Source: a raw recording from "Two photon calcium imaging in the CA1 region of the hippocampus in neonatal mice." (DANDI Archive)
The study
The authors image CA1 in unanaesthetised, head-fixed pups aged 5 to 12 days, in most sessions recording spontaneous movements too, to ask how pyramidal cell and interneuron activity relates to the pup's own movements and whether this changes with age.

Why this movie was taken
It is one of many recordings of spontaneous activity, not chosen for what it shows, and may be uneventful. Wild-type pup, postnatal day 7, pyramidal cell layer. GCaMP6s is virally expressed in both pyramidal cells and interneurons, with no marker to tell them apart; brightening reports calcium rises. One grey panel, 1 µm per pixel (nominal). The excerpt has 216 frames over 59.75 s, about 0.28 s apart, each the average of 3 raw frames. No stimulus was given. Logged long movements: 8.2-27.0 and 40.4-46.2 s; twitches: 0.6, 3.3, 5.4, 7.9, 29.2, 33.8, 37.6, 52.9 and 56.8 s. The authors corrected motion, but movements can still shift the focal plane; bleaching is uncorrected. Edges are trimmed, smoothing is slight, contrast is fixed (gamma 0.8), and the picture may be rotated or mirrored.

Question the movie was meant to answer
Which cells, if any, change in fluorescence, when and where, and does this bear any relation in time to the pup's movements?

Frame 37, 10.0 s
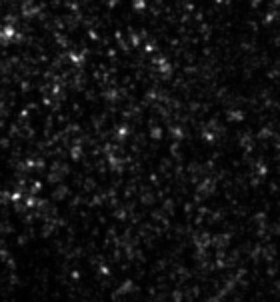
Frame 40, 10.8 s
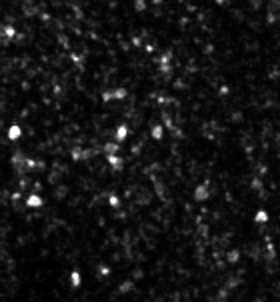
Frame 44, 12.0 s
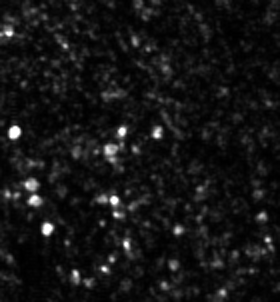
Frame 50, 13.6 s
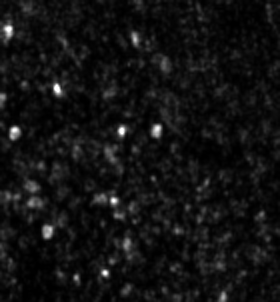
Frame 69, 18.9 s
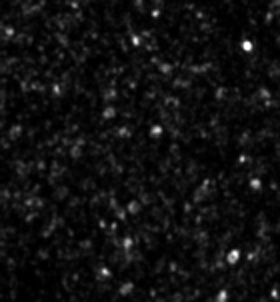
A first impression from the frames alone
The two long movements recruit many of the same cells, in a different order. Seen: cells at matching positions light up in both long movements. The left-margin soma is bright at 10.6-13.6 s and again at 45.3-46.7 s. The compact lower-central cell is bright from 10.0 s and from 42.5 s. The upper-left cell is bright at 13.3-18.9 s and 43.6-45.9 s, the upper-right cell from 15.3 s and at 42.8-44.5 s, and the right-hand soma from about 18.9 s and at 43.4-44.5 s. The soma beside the compact cell is weak at 12.0-13.6 s and very bright from 44.2 s. Most are dim at 35.9-40.9 s, although the right-hand soma is also bright at 30.6-33.9 s. The order differs: the left-margin soma is among the first in one movement and the last in the other. Inference: a set of neurons may be preferentially available during movement without a fixed sequence. The notes describe these cells separately and do not link them across the two movements. The main alternative is that sustained movement holds a particular focal plane, which brings the same cells into view.

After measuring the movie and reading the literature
Some pup neurons rejoin a second long movement
In one recording of a week-old mouse pup, 24 of the 57 hippocampal cells that lit up during a second long movement had also lit up in the first, against about 14 expected by chance and in no detectable fixed order, but slow changes in brain state or small shifts of focus could produce part or all of the excess.

The test this claim most needs, a comparison with measured focal depth, could not be run, and the broader tests are mixed. What follows is limited to two long movements in one P7 recording.

In the first two postnatal weeks hippocampal activity detaches from the pup's own movements. The source study measures how many cells respond to a movement; the finding asks whether the same cells respond again. Five of the six named cells do brighten strongly in both movements. The sixth is doubtful: only one of its two lobes lit in the first movement. Its compact neighbour fired only in the first, and three of the six stay bright into rest.

To escape selection by eye I detected cells automatically. Of 251, 92 had onsets in the first movement, 57 in the second and 24 in both, against 14.5±2.7 when cell and window totals are preserved (p=0.0007; p=0.03 without the named cells). With stricter exclusion of neighbours the excess held in 8 of 8 settings (p 0.002-0.030). 'Many of the same cells' is therefore a minority, about two in five. The left-margin cell moves from among the first to last, and no rank order was detected.

Specificity is weaker. The true alignment of the windows scored best of 20 (z 2.9), but a movie with no long movement was also best of 20 in the same dummy windows (z 1.9), and another reached 2.6 elsewhere. Raw shift ranks were 0.03-0.13. The excess repeats in the P9 movie (15 vs 9.7, p=0.007; p=0.095 at a higher threshold). It is not convincing in the second recording of this pup, where a pause shares as many cells as the bouts do and some non-movement windows also share. So slow state changes may account for some of it.

Focus is the other serious rival. Background texture resembling that at each cell's second peak goes with brightness in all six cells, even after masking active areas (r 0.25-0.59). Against a pure focus effect, lateral shift is at most 0.2 px, rises and decays look like calcium, and left margin, upper-left and right are each dark in some texture-matched frames. Texture may itself be neuropil activity.

I also tested whether these cells avoid the earlier twitch-period burst. They do not: 8 of 20, against 23 of 79 (p=0.42).

The nearest paper opened reports recurring CA1 activation motifs at P3-4 and later ages under nitrous oxide. What remains new is the link to successive movements, which the excerpt suggests but does not establish. Cause and cell type are untested.

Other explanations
1. Movement or state-linked focal plane brings the same cells into view: about 0.25 as the main cause, a likely part-contributor. For: with areas around active cells masked, texture similarity to each cell's L2 peak still correlates with its brightness in 6 of 6 cells (0.25-0.59; 0.31-0.76 unmasked); 43 s resembles 15-17 s (r 0.23-0.30); texture components explain 32-87% of the traces in-sample and predict 4 of 6 cells from the first 35 s to the rest (r 0.46-0.86; other two -0.14, -0.15); texture similarity has a large coefficient for overlap. Against: upper-left is dark at matched frames near 24 s and right at 12.8 s; left margin is 0.08-0.12 at matched frames near 24-25 s; its block match to early L1 falls to 0.03 after masking; upper-right and right outlast movement. Texture may be neuropil activity, so neither side is settled. The needed test, a reference z-stack, could not be run.
2. Slow state changes unrelated to movement make some windows share cells: about 0.2. For: dummy windows and other alignments reach z 1.9-2.6 in twitch-only movies; non-movement pairs share in 682. Against: main is highest at the true alignment, though shifts overlap and 20 is the floor.
3. Unequal excitability or chance: about 0.1. Against: the null fixes each ROI's number of active windows. For: five coarse windows; no correction over settings.

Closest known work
Nearest: PMC9762703 (opened in passages, Graf et al. 2022). Two-photon CA1 in developing mice; recurring activation 'motifs' at P3-4 (5.9 per field, repetition 17.8%), fewest at P10-12, most repeated at P17-19. Same: partial recurrence of active sets in pup CA1. Differs: nitrous oxide used to reduce movement, motifs not tied to movement in passages read, no P7 group. Left as new: the link of recurrence to successive long movements, in one P7 recording and one P9.
PMC9363116 (opened): source; population response to movement, no repeat-membership test found.
PMC7486410 (opened): adult CA1, 9 of 9 early-born GABA cells recruited by locomotion, mostly for the whole episode. Differs: adult, identified cells.
PMC7438055 (opened): DeepCINAC, source pipeline; the assemblies found there are from published barrel-cortex data.
PMC11489827 (opened, term search): nothing relevant found.
PMC9901933, PMC10217913 (search openings only): movement-related prefrontal activity in infant rats; somatosensory-evoked early sharp waves in neonatal hippocampus.

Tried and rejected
- Burst-segregated movement set: tested, not supported.
- Hypergeometric overlap: p=0.15, rejected because every ROI is selected for having an event.
- Raw circular shift: rank 0.03-0.13; high scores near 34-35 s again compare early L1 with the period around L2.
- Fixed sequence: no significant rank correlation at three thresholds; 'no order detected' is not proof of none.
- Whole-movement set: sharing with L2 falls late in L1 (bright ROIs 2/12 then 1/10 for windows from 24 s, against 4/8 and 4/9 from 14-16 s).
- Texture components as a focus covariate: inconclusive.
- Excerpting and averaging: 648 of 12,500 raw frames give only two long movements and could make a slow fluctuation look movement-linked. Three-frame averaging limits onsets to about 0.28 s; it cannot create 1-3 s transients or the order differences of seconds. It is a single plane, not a projection; 0.5 px smoothing is small beside the 11-15 px neighbour exclusion, but out-of-focus light and two-lobed somata can still merge cells. No local processing corrected motion.

